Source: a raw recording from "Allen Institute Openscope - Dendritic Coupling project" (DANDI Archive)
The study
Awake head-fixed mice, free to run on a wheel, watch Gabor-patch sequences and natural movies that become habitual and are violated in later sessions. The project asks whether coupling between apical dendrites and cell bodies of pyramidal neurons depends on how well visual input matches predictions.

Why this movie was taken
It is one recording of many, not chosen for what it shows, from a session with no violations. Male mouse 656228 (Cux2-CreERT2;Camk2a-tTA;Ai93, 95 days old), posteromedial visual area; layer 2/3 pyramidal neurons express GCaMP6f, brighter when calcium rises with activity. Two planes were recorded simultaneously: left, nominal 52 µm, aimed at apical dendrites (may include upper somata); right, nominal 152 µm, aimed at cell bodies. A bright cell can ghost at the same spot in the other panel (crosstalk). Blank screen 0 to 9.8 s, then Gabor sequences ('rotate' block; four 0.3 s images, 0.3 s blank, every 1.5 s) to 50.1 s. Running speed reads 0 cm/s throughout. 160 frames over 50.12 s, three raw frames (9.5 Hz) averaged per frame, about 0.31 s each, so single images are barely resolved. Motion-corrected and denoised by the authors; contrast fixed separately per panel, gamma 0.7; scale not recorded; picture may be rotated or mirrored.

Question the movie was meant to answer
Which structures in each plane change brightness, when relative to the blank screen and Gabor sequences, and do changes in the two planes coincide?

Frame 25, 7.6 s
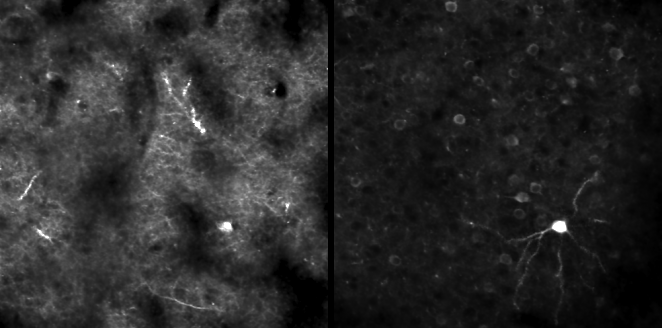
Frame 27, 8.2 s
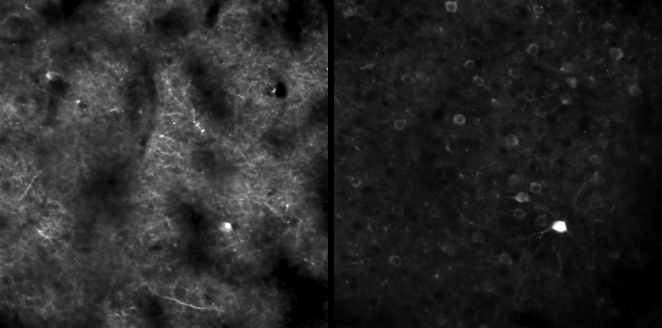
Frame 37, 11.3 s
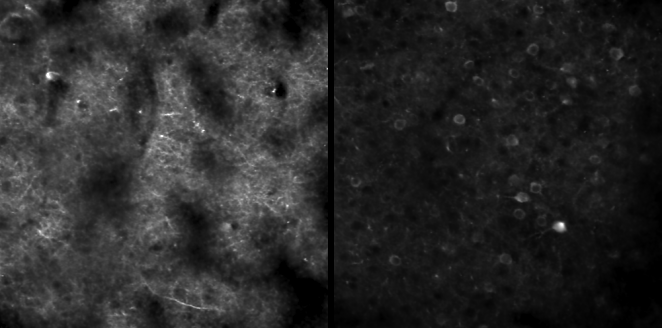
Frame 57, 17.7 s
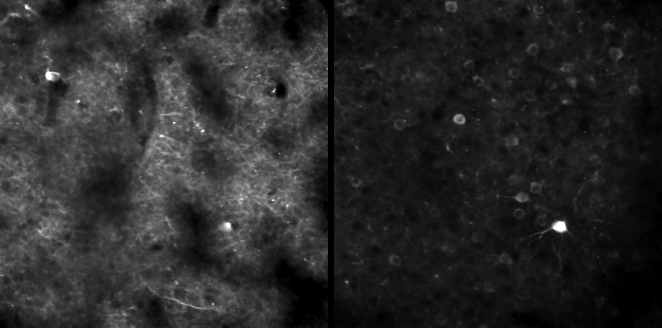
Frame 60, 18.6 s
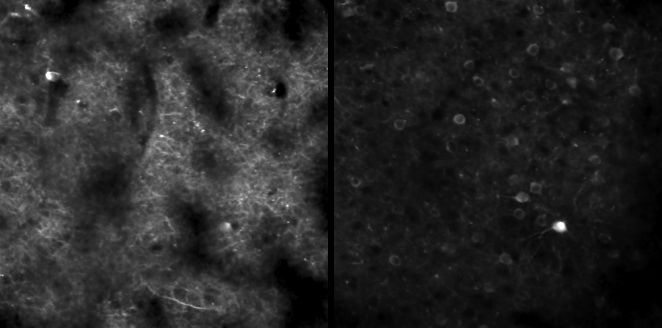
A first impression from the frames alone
Candidate tuft flares only with the strongest dendritic responses of one layer 2/3 neuron. Seen: the beaded branches saturate with the three largest deep-dendrite responses (7.6, 27.7, 33.4 s). They stay dark or almost dark at 17.3, 41.0 and 46.6 s, although the soma is very bright, and respond only slightly at 39.1 s. Before the 27.7 and 33.4 s flares, the soma and deep dendrites begin rising about one frame earlier than the beads. Established: back-propagation into distal dendrites depends on firing frequency and on inhibition. Inference: tuft invasion in this cell is steeply graded, or it needs coincident tuft input. The tuft-soma link is inferred from timing, not traced.

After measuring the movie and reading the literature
Distal branches light up mainly with strongest bursts
In one mouse brain cell, most calcium rises in the cell body fade along its dendrites; in one recording the far upper branches lit up fully in 3 of 8 events, and a second recording of the same cell showed partial responses too, so the branches are not simply on or off.

What cannot be tested comes first: these files hold no spike record, no z-stack, no manipulation of inhibition, and only 480 of 37,455 raw frames, averaged in threes and denoised. Cause and mechanism are therefore inferred, for one cell in one mouse.

What is seen: the bright deep neuron fires many times in 50 s, but its signal seldom reaches the whole arbor. Three of eight measured events raise the deep dendrites by 218-262 units and the beaded shallow branch by 172-319. The other five, with 26-60% of the flare-size soma signal, raise the dendrites by 9-53 and the beads by -1 to 17. Motion and crosstalk do not explain this. Averaging could blur onset order, not remove a flare.

The same-cell link is strong, though untraced. Used as a probe, the bead trace picks out this neuron's dendrites alone above r = 0.8 in 2 of 2 movies.

The interpretation must be narrowed. First, overall the beads follow the deep dendrites with only a mild bend (exponent 1.23); much of the loss already lies between soma and dendrites, and partial clipping of the ghost overstates that part. Second, the sibling recording of this cell has one full flare and three partial bead responses, so the response is graded. Across six usable non-flare events beads are proportionally weaker than dendrites in five. Third, the fall-off with distance along deep dendrites is clear here (0.49 to 0.08) but shallow in the sibling. Fading along the bead branch is clear at 38.8 s here and 44.8 s there, but not at 1.5 s once clipped pixels are dropped. Fourth, an early dendritic rise is clear before one flare, weak before others and absent in the sibling.

The best explanation is established physiology: slow spikes fade, bursts carry further and recruit distal channels. Flares have the steepest soma rises within each movie, but no common cut-off (234 or more here, 197 in the sibling). Indicator nonlinearity probably contributes. Against an amplitude-only rule, no compartment predicts bead size among 11 weak events, and 17.3 s and 38.5 s are in reversed order. A second shallow patch also rose at 37.9-38.2 s without a flare. These may point to local input or inhibition, but rest on few events.

This is a known kind. Nearest opened is PMC6974354, amplitude- and distance-dependent loss in awake layer 5 cells; branch differences in layer 2/3 slices are in PMC8979587. Waters 2003 is likely closer but was not open. What is left as new is one awake layer 2/3 example with partial invasion. Next: bead against trunk for every event over the full session, unclipped and undenoised.

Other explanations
1. Tuft input or lifted inhibition also decides invasion. For: 17.3 s (up-right process 0.26, beads 0.00) vs 38.5 s (0.09, beads 0.08); flare sizes differ by patch (beads 259/319/172, patch 2 152/306/454). Against: no bead flare without somatic firing in 4 of 4 flares; the reversal is one pair, and 0.09 is about 2.5 times frame noise. As an added factor about 25%; as sole cause about 8%.
2. Indicator nonlinearity alone. For: can bend a line into a step. Against: the exponent needed is over 3 at 17.3 s, about 1.5-2.1 in the sibling, about 1 at 38.5 s (inference). Sole cause about 12%; likely contributor.
3. Authors' denoising hid small bead events. Untestable here. Against: small bead signals survive in the sibling and at 38.8 s. About 5%.
4. Beads belong to another cell. Against; untraced. About 5%.
5. Crosstalk or motion: excluded as cause of the flares. Clipping: not the cause of missing bead signal, but distorts slopes.
6. Processing: three-frame averaging blurs onset order and rise rate but cannot turn a flare into none. The excerpt is 480 of 37,455 raw frames, so 3 of 8 may not represent the session. Masks were chosen on flare frames, which favours flares; the non-flare map shows no beads elsewhere on the branch.

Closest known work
Nearest opened: PMC6974354, layer 5, awake mouse V1, GCaMP6s/f. At least 40% of somatic events fade with distance and amplitude before the tuft; ex vivo, distal signals need spiking above about 50 Hz. Left as new here: one layer 2/3 cell in area PM, with events stopping partway.
PMC8979587 (opened): layer 2/3 slices; sister branches differ in spike-evoked calcium, bursts recruit most weak ones. Slice only.
PMC6821494 (opened): layer 2/3 dendrites, awake motor cortex; almost no independent dendritic events.
PMC3693071 (opened): layer 2/3 critical frequency averaged 67 Hz for two spikes, found in 5 of 12 recordings.
PMC13050696 (opened): review of unreliable back-propagation.
PMC10860604 (opened): see source field.
Not open: Waters et al. 2003, PMC6740370, 'Supralinear Ca2+ influx into dendritic tufts of layer 2/3 neocortical pyramidal neurons in vitro and in vivo' (title via), probably the closest; Larkum et al. 2007, PMC6672209.
Search opening only: PMC12929537, human layer 2/3 slices.

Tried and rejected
Crosstalk, motion, repeated frames. All-or-none tuft: rejected by 3 partial events in the sibling. My earlier statement that the second shallow patch (287,205) fires only at full flares is withdrawn: it is silent at 3 of 3 sibling partial events, but its box rises 62-64 units at 37.9-38.2 s here (noise about 9), before the bead end lights at 38.8 s, and the event windows of checks missed those frames. A second cell is also active then. Up-right process vs basal as predictor of beads: not significant over 11 events; a difference score gives 0.61, p 0.047, post hoc and pooled, not claimed. Threshold fit stuck in a poor minimum. Ghost linearity against the unclipped soma core: untestable, 28 low frames, r 0.04. Control: a second cell's deep segment and shallow branches follow near-linearly (r 0.976; 439 vs 273, 125 vs 95), so the method does not force a step; but 3 small events (6.9, 17.3, 43.5 s) show little shallow signal, perhaps from a neighbouring soma, and its mask clips. That cell is co-active within a frame or two of 2 of the 3 flares here (27.7, 33.2 s). A check pairs in other mice: mostly shallow slopes, not interpretable.

